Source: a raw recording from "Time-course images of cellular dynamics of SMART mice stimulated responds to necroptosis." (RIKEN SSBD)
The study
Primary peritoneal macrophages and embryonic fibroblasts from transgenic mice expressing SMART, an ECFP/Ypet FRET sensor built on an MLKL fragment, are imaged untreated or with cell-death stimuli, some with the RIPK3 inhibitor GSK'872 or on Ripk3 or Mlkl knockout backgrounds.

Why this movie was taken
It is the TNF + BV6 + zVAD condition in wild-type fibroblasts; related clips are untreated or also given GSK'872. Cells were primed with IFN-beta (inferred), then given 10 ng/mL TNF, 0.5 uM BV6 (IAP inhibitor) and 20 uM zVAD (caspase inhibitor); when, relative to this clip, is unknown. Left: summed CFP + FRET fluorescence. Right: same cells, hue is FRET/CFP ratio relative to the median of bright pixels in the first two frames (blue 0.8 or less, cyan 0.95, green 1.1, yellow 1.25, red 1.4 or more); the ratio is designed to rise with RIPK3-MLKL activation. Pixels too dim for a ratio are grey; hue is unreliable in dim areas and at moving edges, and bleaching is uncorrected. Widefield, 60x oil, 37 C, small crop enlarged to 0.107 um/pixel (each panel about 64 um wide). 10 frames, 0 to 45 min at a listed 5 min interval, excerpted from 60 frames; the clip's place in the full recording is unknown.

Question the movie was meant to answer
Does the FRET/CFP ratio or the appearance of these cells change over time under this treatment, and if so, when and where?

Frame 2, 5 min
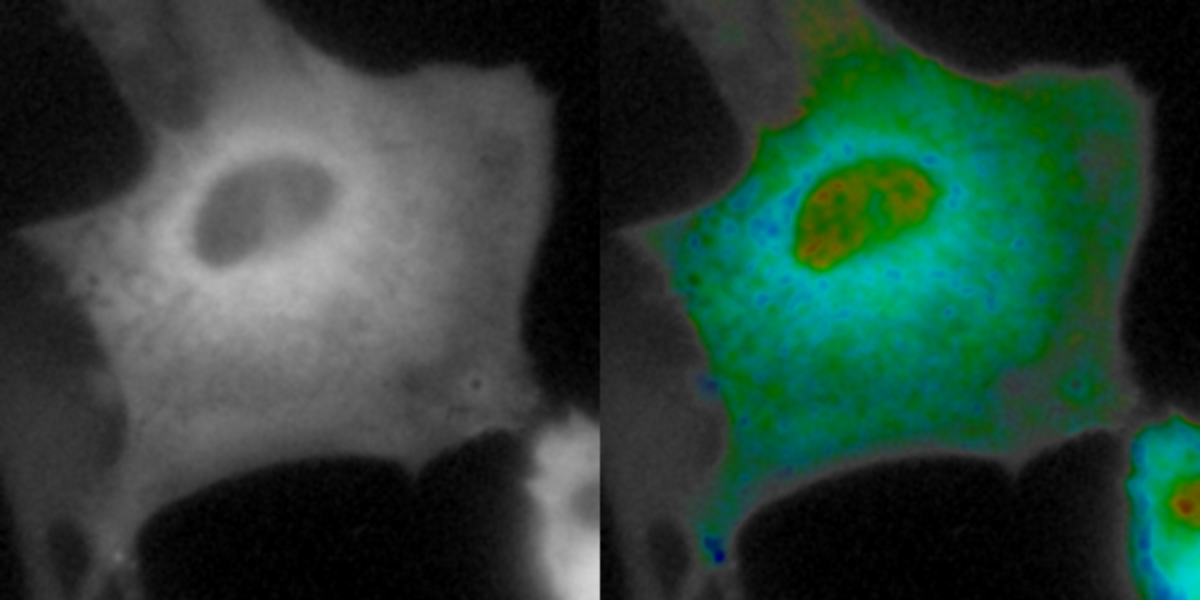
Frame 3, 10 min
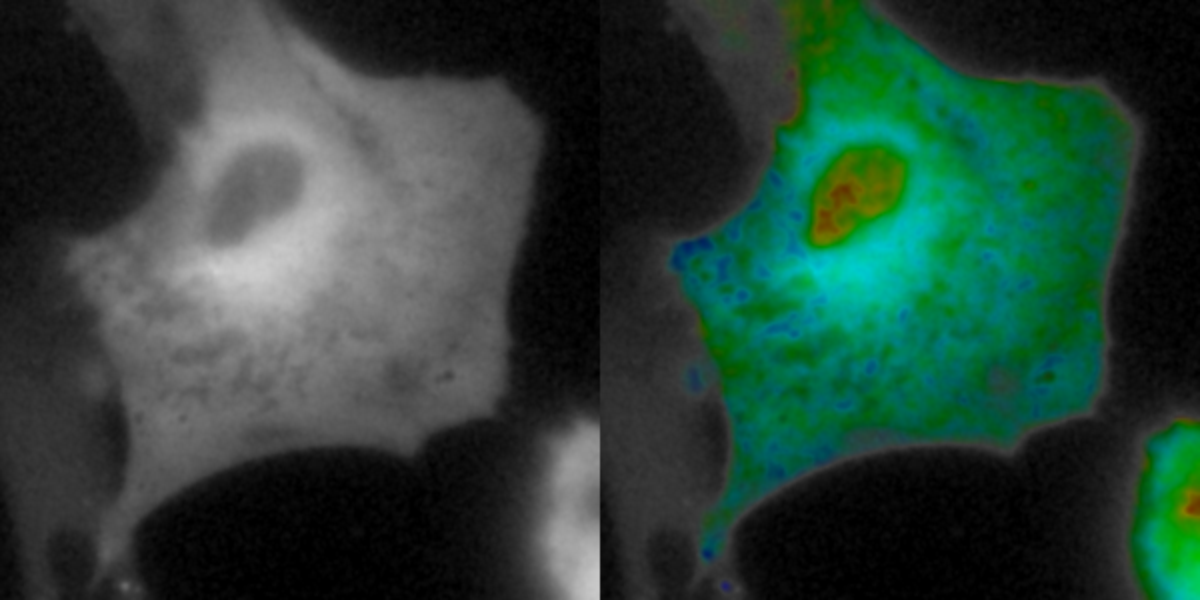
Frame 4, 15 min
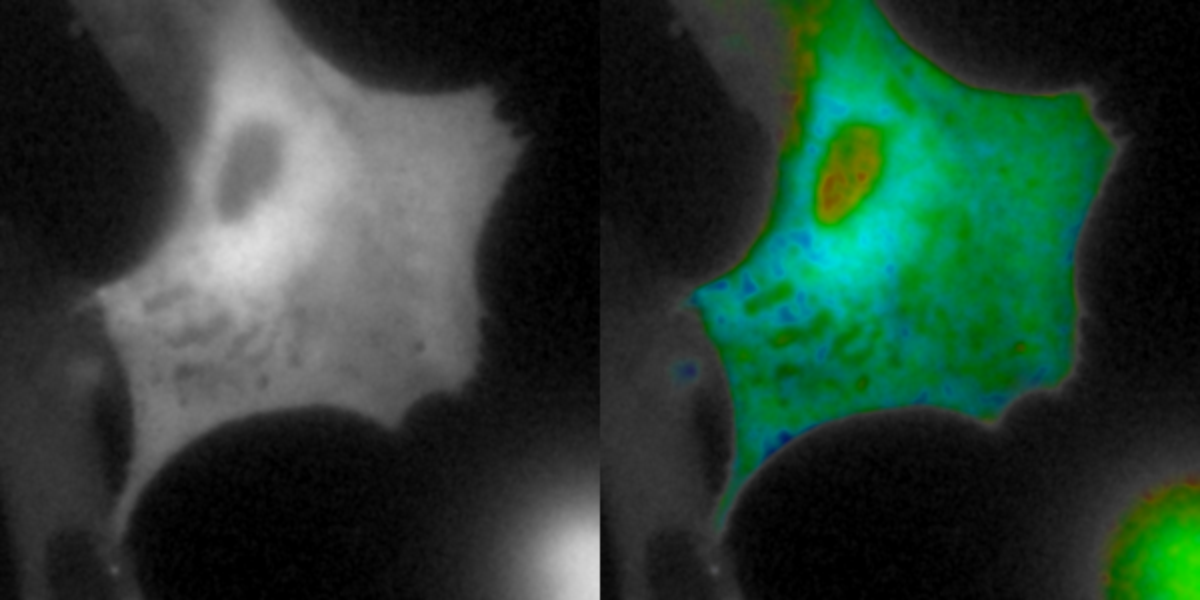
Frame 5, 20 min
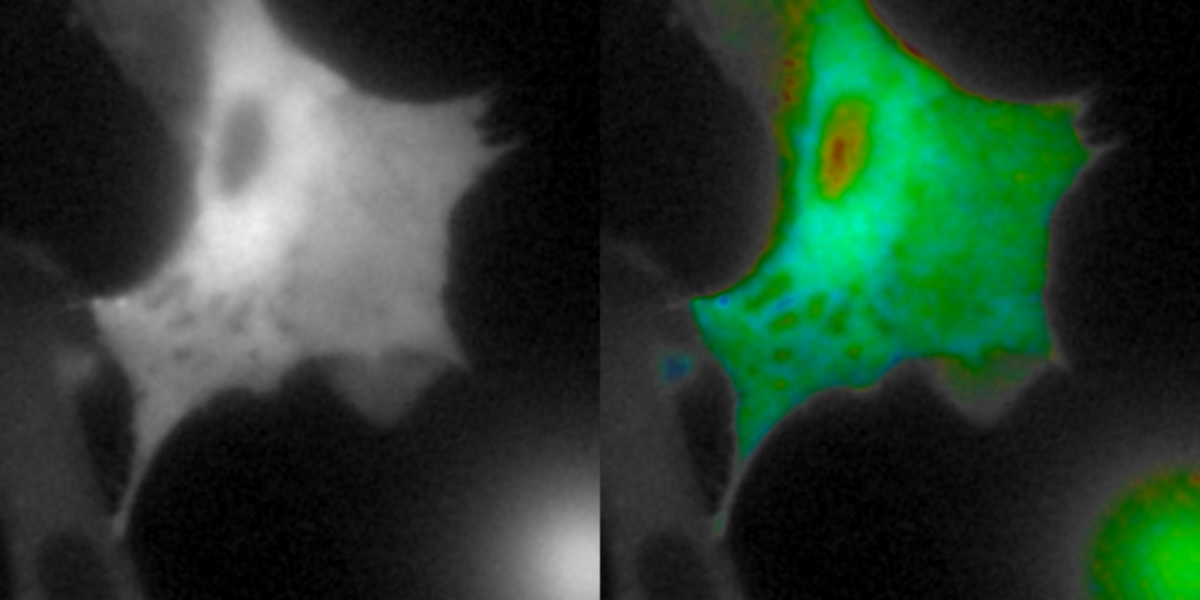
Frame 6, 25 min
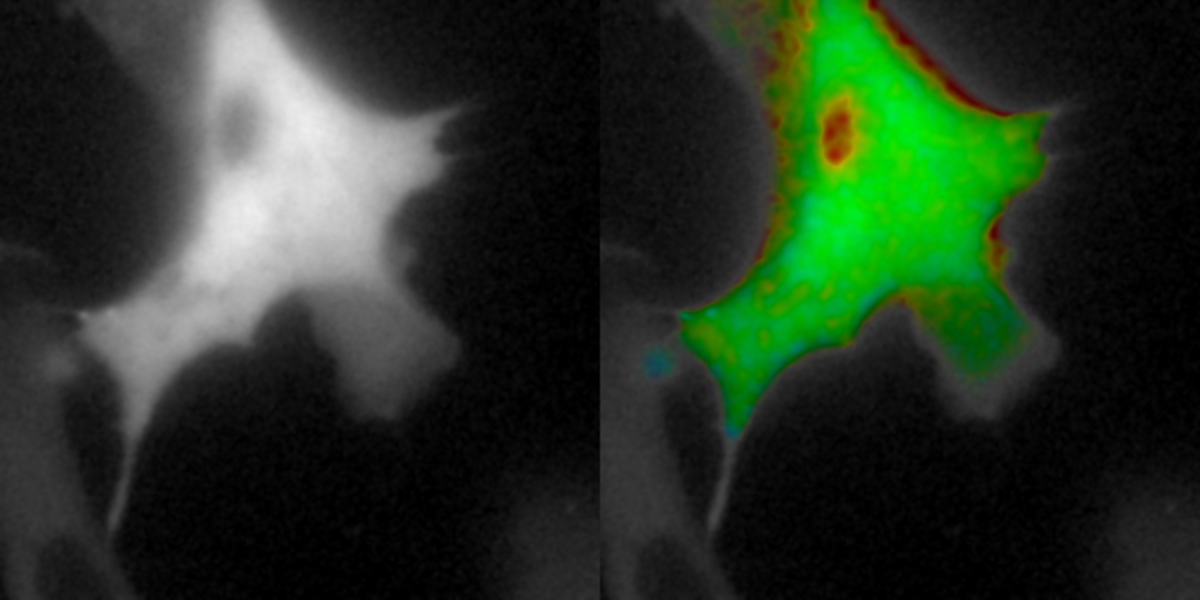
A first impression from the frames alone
Loss of ruffling and contraction start about 10 min before the broad SMART rise. Seen: the ruffled lamella becomes a smooth edge by 5 min and the cell draws inward by 10 min, whereas the cytoplasmic ratio rises broadly only at 20 min and strengthens to 30 min. No obvious blebbing accompanies the contraction. Inference: the cytoskeletal change could lie upstream of MLKL (RIPK1, RIPK3 or a direct drug effect), or the sensor could lag weak early MLKL activity. It is also possible that rounding itself raises the measured ratio, so the order does not prove a cause.

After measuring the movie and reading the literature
Dying fibroblast shrinks before its death sensor brightens
In 1 of 1 fully visible fibroblast dying under TNF, BV6 and zVAD, the edge stops ruffling and the cell and nucleus shrink about 10-15 minutes before the RIPK3-MLKL sensor clearly rises, but no test here shows what causes the shrinkage.

What is missing comes first: no Mlkl- or Ripk3-knockout fibroblast movie with this treatment is offered, myosin was not blocked, and the count is one whole cell plus one cropped cell. The order of events can be measured; its cause cannot.

A fibroblast given TNF, an IAP inhibitor and a caspase inhibitor goes from ruffled and spread to a bright ball in about 35 min. Its right edge is smooth by 5 min and moves inward from 59.0 to 51.9 um by 15 min while a neighbouring patch stays still. Its nucleus, outlined by two methods, falls from 152-163 to 75-84 um2 by 10 min and 55-56 um2 by 15 min. The perinuclear ratio over those frames is flat: 0.980, 0.963, 0.974, 0.986. It then reaches 1.022 at 20 min and 1.115 at 25 min. Retraction therefore leads the clear rise by about 10-15 min. A weak rise at matched brightness by 15 min lies within the wander of untreated cells, so an earlier sensor onset is neither shown nor excluded. The cropped neighbour is compatible, with a lag of at most 5-10 min.

The controls temper this. Two untreated crops show no such sequence. One GSK'872 cell survives, its nucleus varying between 68 and 108 um2, but it rounds to divide: area drops first, then the ratio rises by 0.04-0.06. So 'shape first, small ratio rise second' also occurs with RIPK3 inhibited, and the 20 min step in the dying cell is no larger. The later rise, about 0.18 by 30 min, is three to four times larger and needs another cause; the source paper's GSK'872 result points to RIPK3.

Because imaging is widefield, shrinking area may be rounding in depth and not loss of volume. The excerpt hides the drug addition time, and the ruffled state is a single frame.

The source paper plots maximum ratio change and, in the passages read, does not time contraction. The first SMART paper times the ratio against dye entry, HMGB1 release and burst. Rounding in necroptosis is already described. What remains new is the order and size in this one cell.

The likeliest account is ordinary necroptotic retraction seen before a bulk sensor responds (about 60%, inferred). MLKL-independent contraction is possible (about 12-15%). Mlkl-knockout SMART fibroblasts given the same treatment would decide it, with nuclear area as shape readout and mitotic rounding as ratio control.

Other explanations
1. Contraction upstream of or independent of MLKL (RIPK1, RIPK3, BV6/TNF). About 15%.
For: shape and nucleus change before the clear rise; no death-contraction in the one GSK'872 movie.
Against: n of 1, plus 1 cropped; no Mlkl-knockout TBZ movie; sensor sensitivity unknown. A pure direct drug effect is disfavoured because the same drugs are in the GSK'872 clip, but that clip's phase is unknown.

2. Rounding itself raises the measured ratio (thickness, defocus, nuclear-cytoplasmic overlap or mixing). About 10% as main cause of the whole rise; a likely contributor at 20 min.
For: the GSK'872 cell shrinks from 940 to 694 um2 at 100-115 min, ratio 0.94 through 110 min and then 0.98-1.00.
Against: that is 0.04-0.06 versus about 0.18 by 30 min in the TBZ cell, which also rises at matched brightness and while still attached at 25 min. The 20 min step (+0.04) is no bigger than the mitotic effect, so true activation could begin as late as 25 min. Nuclear mixing makes mitosis an imperfect control.

3. Pre-mitotic or migratory retraction coincidental to death. About 10%.
For: the GSK'872 cell retracts before mitosis.
Against: no division seen; nucleus shrinks to about a third by 15 min, whereas the pre-mitotic nucleus stays at 68-96 um2 in the last 25 min before its boundary is lost.

4. Drift, focus, spliced frames or display processing. About 5%.
Against: fixed patch and progressive change through 15 min. Defocus matters from about 30 min.

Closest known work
Nearest: PMC9722793 (opened; source). Same cells, sensor and stimulus; reports the ratio rise and GSK'872 block. Left as new: only the order and size of edge and nuclear shrinkage relative to the ratio, in 1 whole cell. Its tubule-occlusion-before-ratio-peak result is an analogue in tissue.
- PMC6203740 (opened; original SMART paper). MEFs and L929 with TBZ; times ratio against SYTOX, HMGB1 release (about 43.8 min) and burst; rise lost in Mlkl-/- MEFs. A text search for 'round', 'shrink', 'retract', 'contract', 'detach' returned no passage on these.
- PMC8413278 (opened). Rounding and swelling as necroptotic features in L929; no MLKL sensor, no order.
- PMC7305196 (opened). Single-cell MLKL chronology in human epithelial cells: clusters, trafficking along actin and microtubules, hotspots, swelling, lysis. No fibroblast contraction timed in the passages read.
- PMC6994697 (opened). Lytic death stays adherent, with swelling and no significant nuclear shrinkage; differs from this cell (other cells and drugs).
- PMC10280138 (opened). Necroptotic cells become softer; mechanics only.
- PMC5752838 (opened). Review: swelling and rupture for necroptosis; detachment and rounding under apoptosis.
- PMC6551708 (opened). SMART overview; no order of shape and ratio found.

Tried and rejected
- First nuclear segmentation failed in most frames. Replaced by ratio contrast and checked with an independent grey-contrast outline and in the GSK'872 cell.
- Claim of a real weak ratio rise at 10-15 min: withdrawn as insecure after measuring the same fixed-brightness bin in untreated cells. Against this withdrawal: the controls drift mostly down, the TBZ cell up.
- Drift estimate after 15 min rejected because of blur.
- 0 min cell area underestimates the cell; edge position used.
- Whole-field median ratio mixes cells and brightness; replaced by per-cell measures.
- Background-offset bias: in the first frame dim pixels read higher than bright ones (1.08 versus 0.96). On that basis brightening would lower the ratio, so it cannot create the rise but could hide an early one.
- Projection, excerpting: widefield, so projected area falls when a cell or nucleus rounds up in depth; nuclear volume loss is not shown. The 10-frame excerpt hides when drugs were added and whether ruffling had paused before. Hue decoding and smoothing limit small ratio changes. None of these would make the edge move inward.
- Searches gave no direct report of this order in titles and abstracts; open-access only.

